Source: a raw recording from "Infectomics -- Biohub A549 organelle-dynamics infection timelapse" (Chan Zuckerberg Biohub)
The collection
Live A549 human lung adenocarcinoma cells carrying fluorescent reporters were filmed over time on Mantis, a combined label-free and light-sheet microscope, under three conditions: uninfected, dengue virus (MOI 5) and Zika virus (MOI 5), with 81 fields each for this marker.

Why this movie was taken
It is one field of the dengue well, not chosen for what it shows, so it may be uneventful. Left panel: fluorescence, green = CAAX-mScarlet (plasma membrane), magenta = H2B-IFP (nucleus). Right panel: label-free phase of the same field, one plane. 11 frames, 120 min apart, from 5 h to 25 h after infection (taking the archive's 'hours post perturbation' as the first frame); 0.260 µm per pixel. No channel reports which cells are infected. Fluorescence is a projection that may not span the cells' whole depth, reduced in size and shown with gamma 0.7; the brightest parts can saturate. Bleaching, drift and focus are not corrected. Fields of one well can overlap, so they are not independent replicates.

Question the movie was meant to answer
What, if anything, changes in the cells' membrane, nuclei, shape and number over this period after dengue virus was added, compared with uninfected and Zika wells?

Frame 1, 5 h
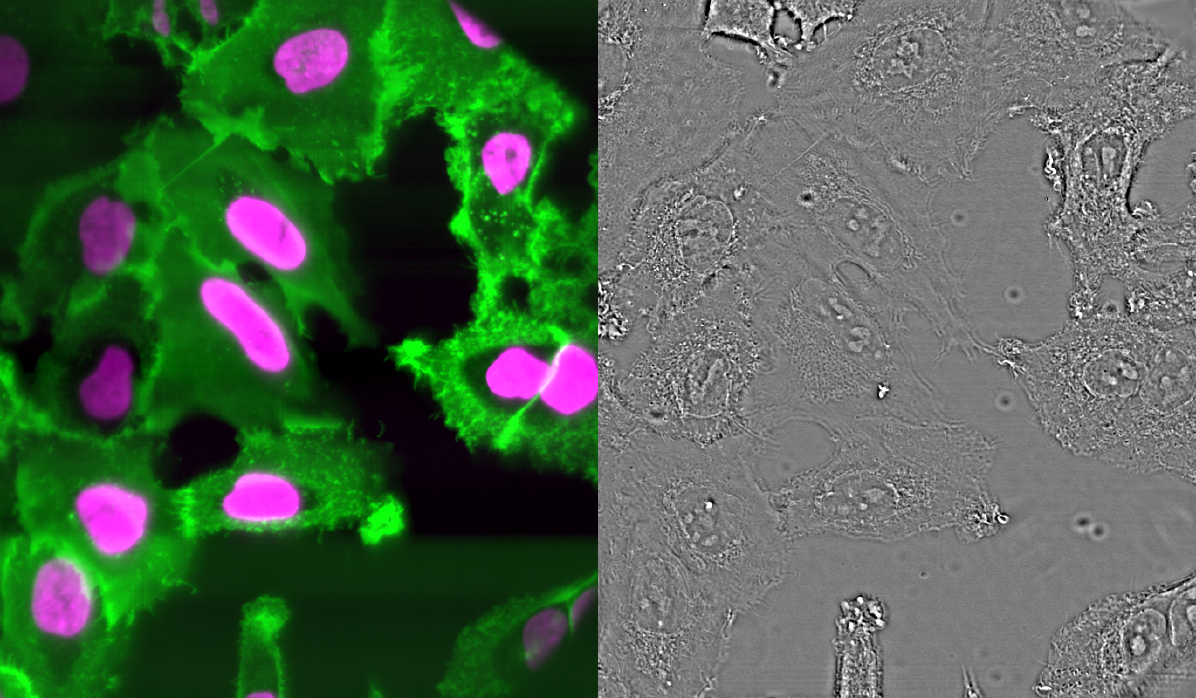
These A549 cells are an epithelial-derived lung carcinoma line that adheres, crawls and divides. CAAX-mScarlet, anchored by a lipid tail to the inner face of the plasma membrane, reports edges, protrusions and some internal membrane; H2B-IFP, built into nucleosomes, reports chromatin. In other work, dengue virus enters by endocytosis, fuses from endosomes and replicates on remodelled ER in the cytoplasm, with progeny usually released from roughly half a day onward. The experiment asks whether that hidden programme eventually alters shape, nuclei or survival; neither reporter shows which cells are infected.

At 5 h the population looks viable and in interphase. Nuclei are smooth-edged ovals, with nucleoli clear in phase and no condensed mitotic chromosomes or fragmented chromatin. The layer is subconfluent, leaving open substrate to crawl into. Some cells are thin and broadly spread, while others carry dense surface projections and ruffled tips. The narrow cell on the far side of the central gap looks thicker and more contracted, with CAAX puncta that are probably endosomal. Below it, two nuclei lie against a bright membrane line, probably a boundary between neighbours, possibly recent sisters. Signal varies between cells, probably reflecting expression and thickness. None of this variety can be assigned to dengue, so it serves as the baseline.

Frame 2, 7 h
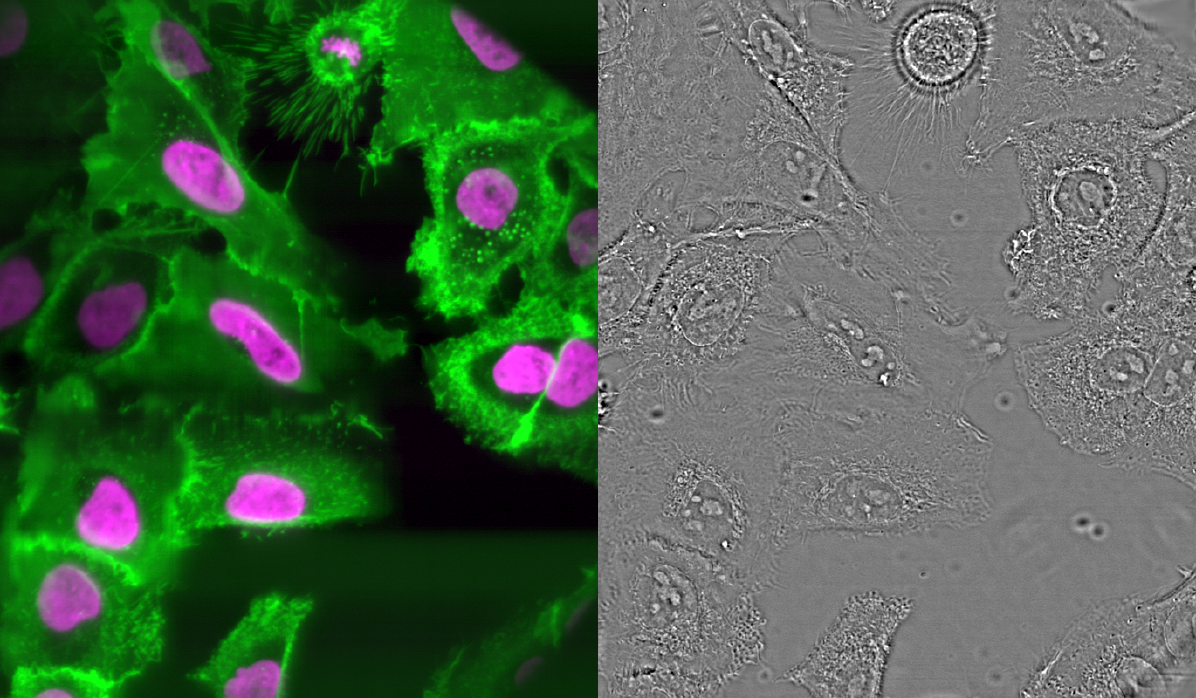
One cell has probably entered mitosis: the broadly spread cell at the top of the field, in interphase at 5 h, is the likeliest source of the ball now beside its old position. Its H2B has gathered into a compact, irregular mass and no nuclear outline remains, which fits prometaphase or metaphase. In mitotic cells generally, adhesions disassemble while cortical actomyosin and osmotic pressure round the cell; here CAAX-labelled retraction fibres still radiate across the substrate, marking its former footprint and probably guiding respreading. Early death is less likely without blebs or scattered chromatin, but daughters would settle it.

The narrow cell I called contracted has spread and its nucleus has rounded, so that shape was transient. Its CAAX vesicles are larger and some look ring-like, probably endosomes or macropinosomes, not evidence of infection. The two elongated cells have shifted apart by crawling, while the paired nuclei keep their shared membrane boundary.

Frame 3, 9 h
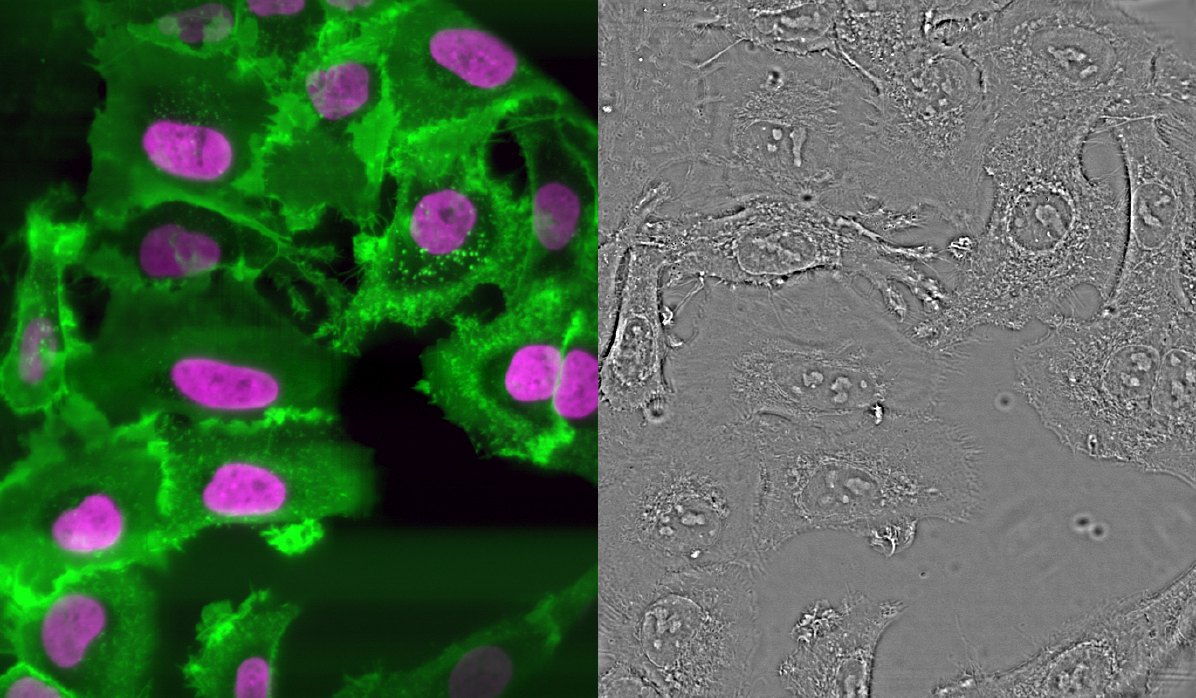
The mitotic cell has left mitosis, and the outcome fits completed division rather than death. The rounded ball and its radial retraction fibres are gone, no fragmented chromatin remains, and a spread cell with a decondensed interphase nucleus and nucleoli now occupies that area. A second daughter may be one of the nuclei newly at the top edge, but two hours between frames leaves cytokinesis and their parentage unseen.

Neighbours are also closing the upper part of the gap. The vesicle-bearing cell has advanced into it with fine protrusions, and its CAAX vesicles now gather on one side of the nucleus, probably through microtubule-based traffic. Another cell has stretched between the two elongated cells, extending branched processes toward the gap. The lower elongated cell's bent nucleus has become a smooth oval, suggesting relieved mechanical constraint. At the left edge, a narrow cell has appeared or contracted; its cause is unclear. Apparently normal division and migration say nothing about whether these particular cells are infected.

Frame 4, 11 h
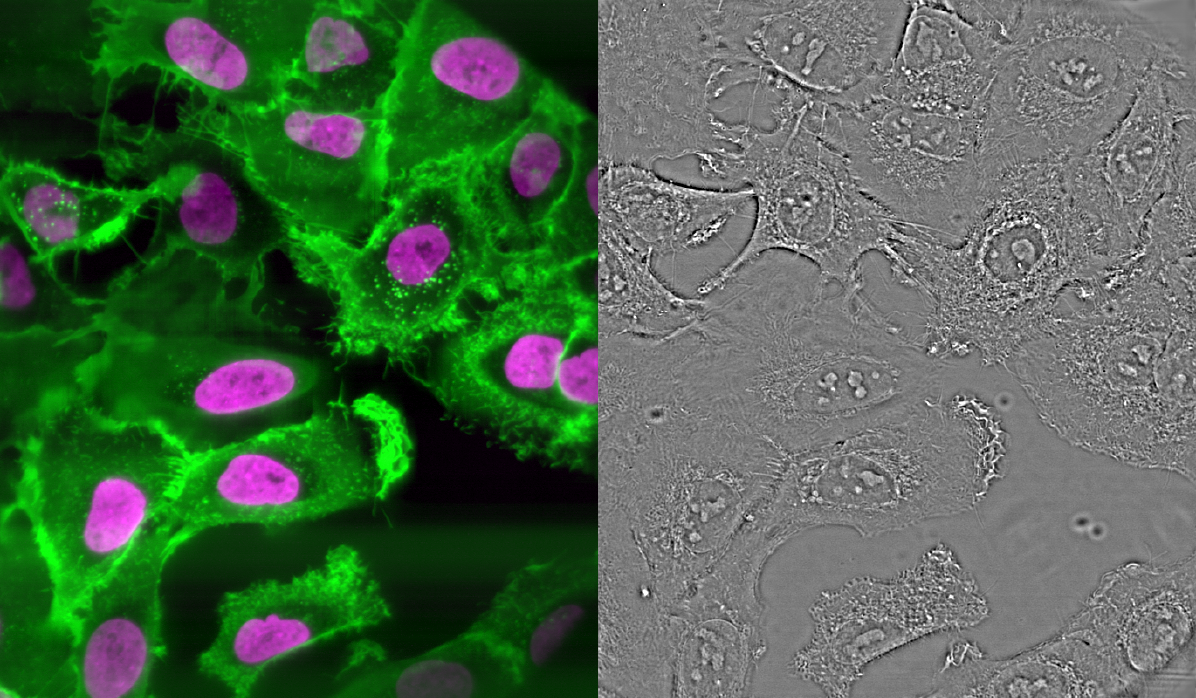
The cells are mainly migrating. The cell beside the central gap has concentrated its protrusion at one front: the ruffle on its lower flank at 9 h is gone, and a crest of folded CAAX-rich membrane now caps the side facing open substrate. Such ruffles are usually driven by Rac–Arp2/3 actin assembly. Its boundary with the cell behind shows finger-like interdigitations, probably contacts under tension as it pulls forward. That neighbour's nucleus has lengthened, consistent with stretch. The rough-surfaced cell below has also crawled further into view.

The upper of the two elongated cells, recognisable by the cleft in its nucleus, has crawled about 25 µm to the top edge in two hours, drawing out thin CAAX retraction fibres across the substrate it left. Beside it, where the dividing cell's probable daughter lay, there are now two similar-sized nuclei; they could be the sisters, but crowding and entry from the edge leave their parentage uncertain. The branched cell has become star-shaped with concave edges, suggesting contraction between anchored arms.

The paired nuclei remain together, and no nucleus is condensed or fragmented. If dengue is replicating here, it has not visibly stopped migration or caused death.

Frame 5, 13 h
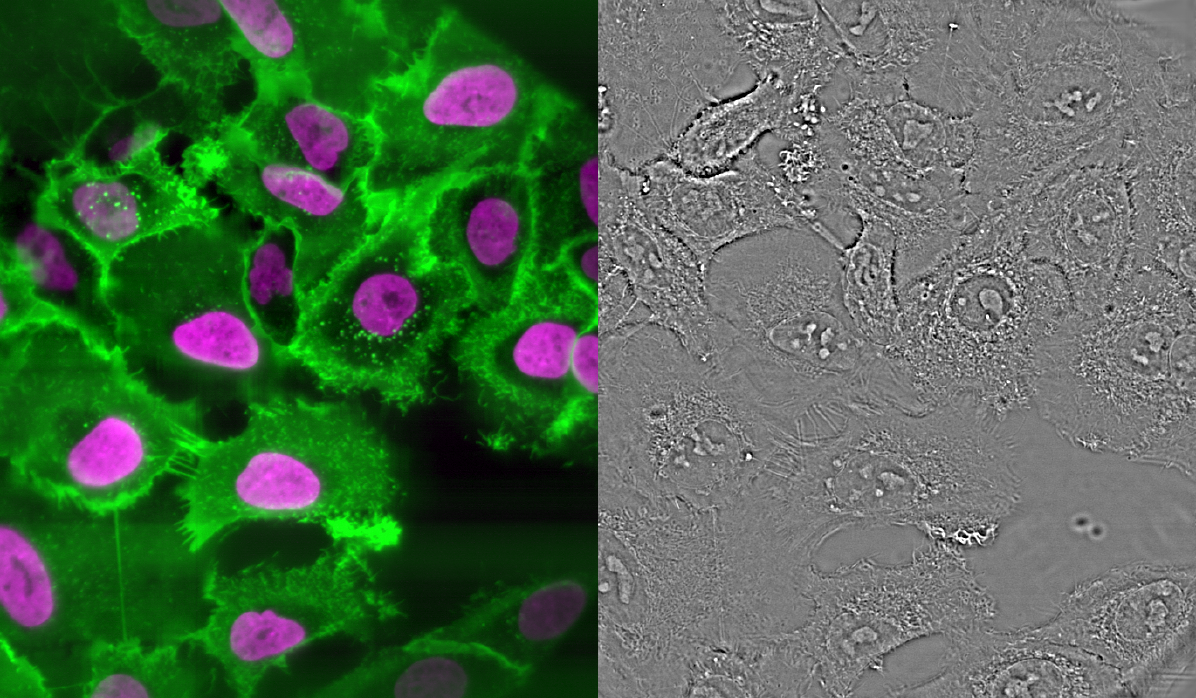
The layer is still rearranging by crawling and contraction. The star-shaped cell has probably pulled in its arms to become the narrow spindle now wedged beside the vesicle-bearing cell. Its H2B outline is lobed, suggesting a nucleus folded by lost spreading or squeezing from neighbours, rather than the dense fragments expected in apoptosis. The thin, broad cell below it has moved its nucleus and lamella into the vacated area.

The ruffling cell has lost its crest on the old front and broadened into a wide lamella; folded CAAX-rich membrane now lies on its lower side, facing the rough-surfaced cell, which has spread up toward it. At its rear, the finger-like contacts have drawn out into strands. The neighbour's nucleus has rounded, consistent with reduced stretch as that cell spreads.

A thick, contracted cell and clumped membrane have appeared near the upper gap; ruffling, blebbing and early injury remain possible. With no mitotic or fragmented nucleus evident, none of this identifies a dengue effect.

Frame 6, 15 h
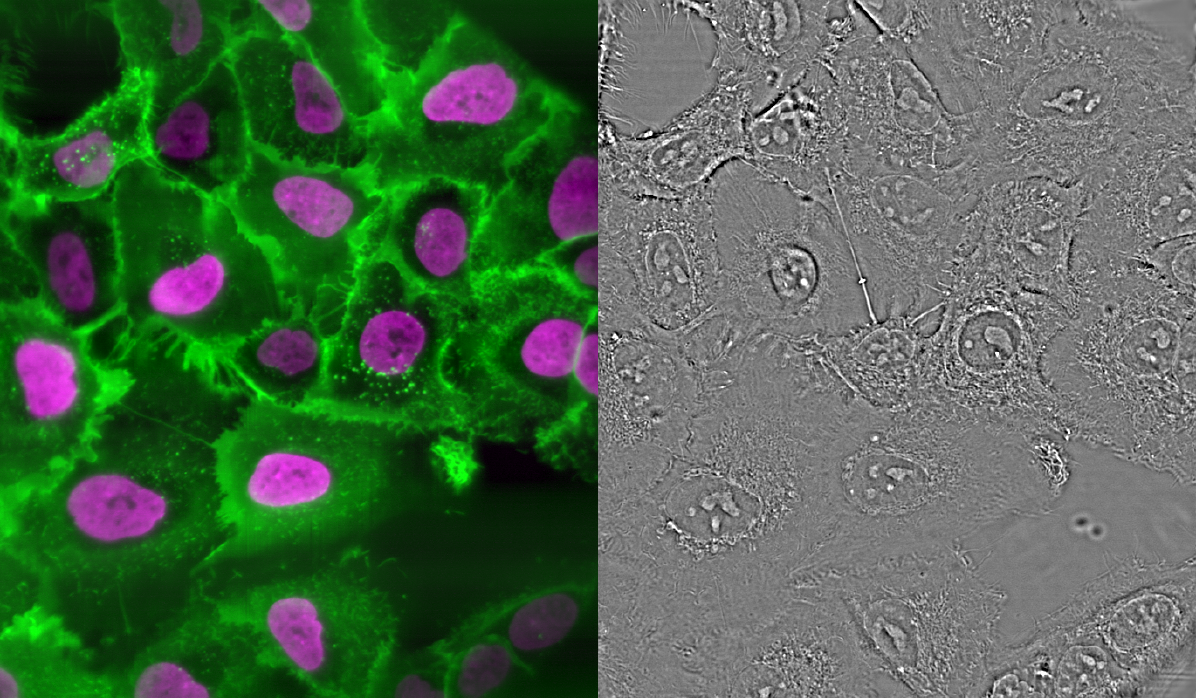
The layer is closing internal gaps while substrate opens at the upper-left edge, where a thin lamella has withdrawn and left retraction fibres. The spindle-shaped cell probably slid out from between its neighbours and settled lower, beside the vesicle-rich cell; a straight tether in phase likely marks its trailing attachment. Its nucleus is rounder and less lobed, favouring reversible squeezing over apoptosis. The thin, broad cell has moved back upward, its nucleus now indented with CAAX puncta at the notch, possibly a centrosomal endosome or Golgi cluster.

The former ruffling cell's membrane folds now face the remaining open substrate, so its protrusive activity probably moved along the edge. Its finger-like rear contacts have gone: that neighbour apparently crawled away and another, larger-nucleus cell took its place.

The clumped membrane near the upper gap has dispersed without fragmented nuclei there, making injury less likely. Recovery of shape does not show whether these cells are infected.

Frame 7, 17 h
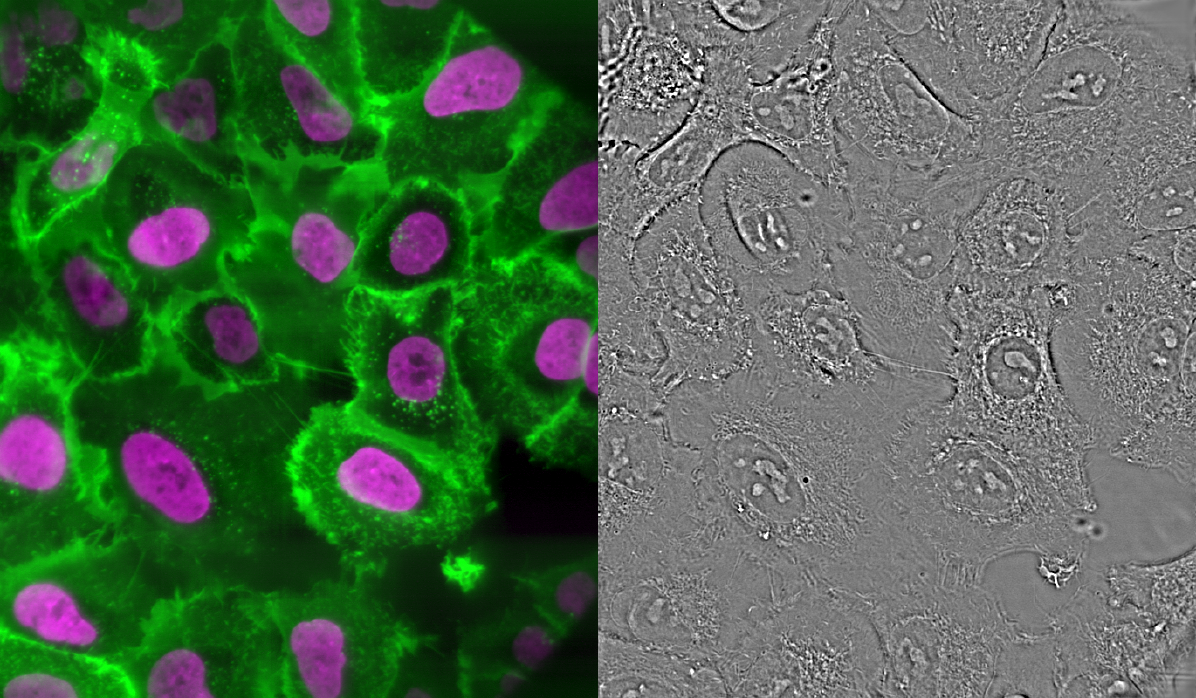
The layer is gaining cover in one place and losing it in another. A granular cell has spread over the upper-left opening, leaving no bare substrate there. Beside the central gap, the broad former ruffling cell has gathered into a compact, thicker body with a CAAX-rich serrated rim, and its nucleus has shifted toward the vesicle-rich cell; here some substrate is exposed again. Myosin-driven retraction probably outpaced its adhesion turnover. The membrane folds I read as its protrusive front now lie apart from it at the gap margin, so they may be shed membrane or another cell's ruffle.

The spindle-shaped cell has crawled away from the vesicle-rich cell, leaving taut membrane tethers. They run mostly over a thin CAAX-labelled lamella, so a neighbour already underlies most of that space. The vesicle-rich cell has lengthened, with spikes along the side being vacated, suggesting retraction fibres. The notched nucleus has a shallower indentation, so its deformation is partly reversible.

Around the granular cell lie several separate H2B bodies: two of nuclear size and one small. They are dim and smooth-edged rather than small and bright, which fits a multinucleated or micronucleated cell, or overlapping neighbours, better than apoptotic condensation. One such cell cannot be attributed to dengue.

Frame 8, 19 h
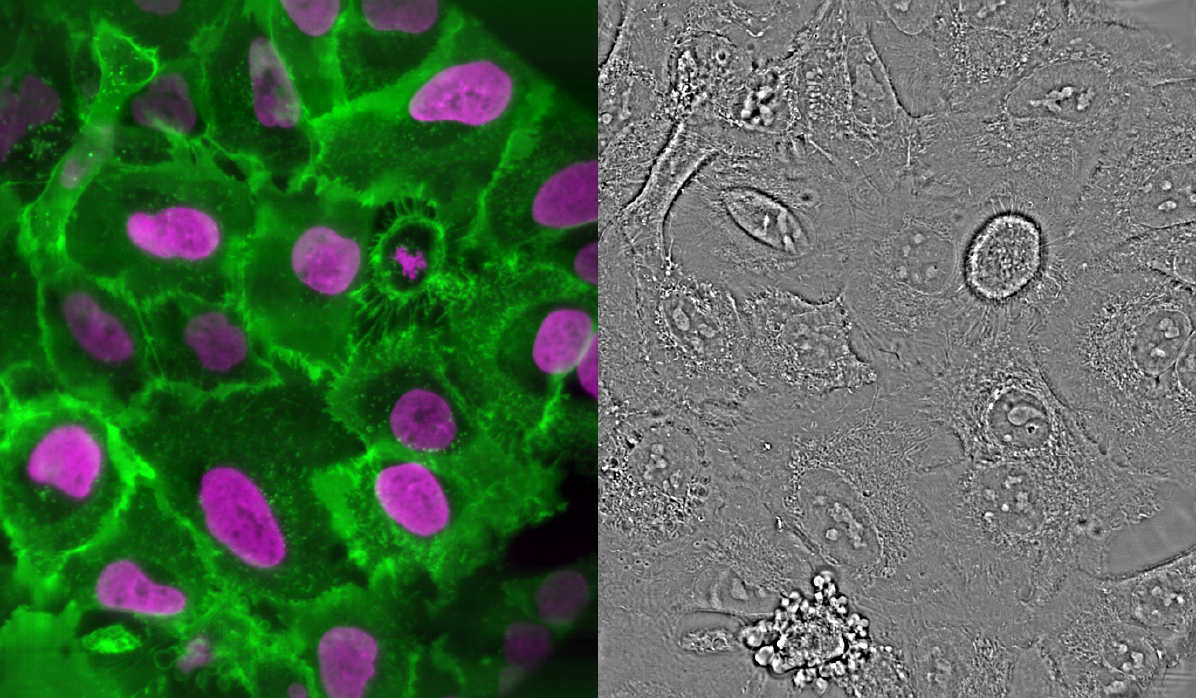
Proliferation and probable death now occur in the same field. The oval cell above the vesicle-rich cell has entered mitosis: its H2B has condensed into a ragged central mass without a nuclear outline, fitting prometaphase or metaphase, while its body has rounded up, leaving radial CAAX retraction fibres. At least this cell can still enter mitosis at 19 h, whatever its infection status.

Near the lower edge, phase shows a cluster of bulging blebs with only weak, small H2B bodies beside it, most consistent with late apoptosis. In apoptosis generally, caspase-activated ROCK drives such blebbing. The cell may have died here, where an intact interphase nucleus lay at 17 h and is no longer evident, or its remains may have drifted in. Dengue can kill cells, but isolated deaths also occur in uninfected cultures.

Around them, the contracted cell has respread with a broad lamella, so that contraction was reversible, and the tethers are gone beneath meeting neighbours. The granular upper-left cell appears to have survived: its area now holds a large, dim, lobed nucleus with a small separate H2B body and scattered CAAX puncta, and no blebs or condensed chromatin. That favours a cell with an abnormal, probably micronucleated nucleus over one undergoing apoptosis.

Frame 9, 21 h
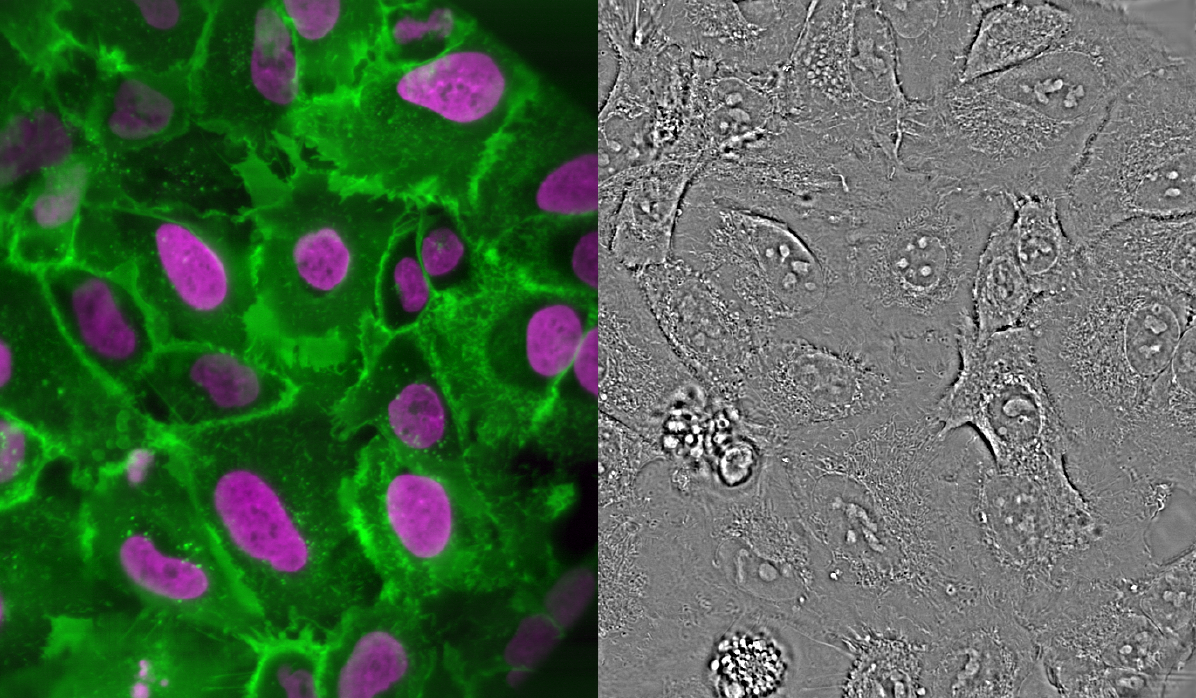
The cell that was in mitosis at 19 h has divided successfully. Its chromatin has separated into two small, decondensed nuclei, each in its own narrow cell, with a CAAX-labelled boundary between them and nucleoli visible again in phase. Here both daughters can be identified, which the first division did not allow. The radial retraction fibres have gone, and the daughters are only beginning to respread. The vesicle-rich cell below them has drawn in its edges, becoming thicker and concave-sided.

Death or its debris is also more evident. The lower blebbed cell has become a compact granular body with weak H2B fragments and has shifted, so apoptotic remains here can move. A second blebbed cluster, carrying CAAX-lined vesicles and a small H2B body, now lies near the left edge. The large bright nucleus previously there is no longer in place. That cell may have died, or crawled outward to become the partly visible edge cell while debris settled behind it. Most neighbours remain spread with intact nuclei, so no dengue-specific effect can be assigned.

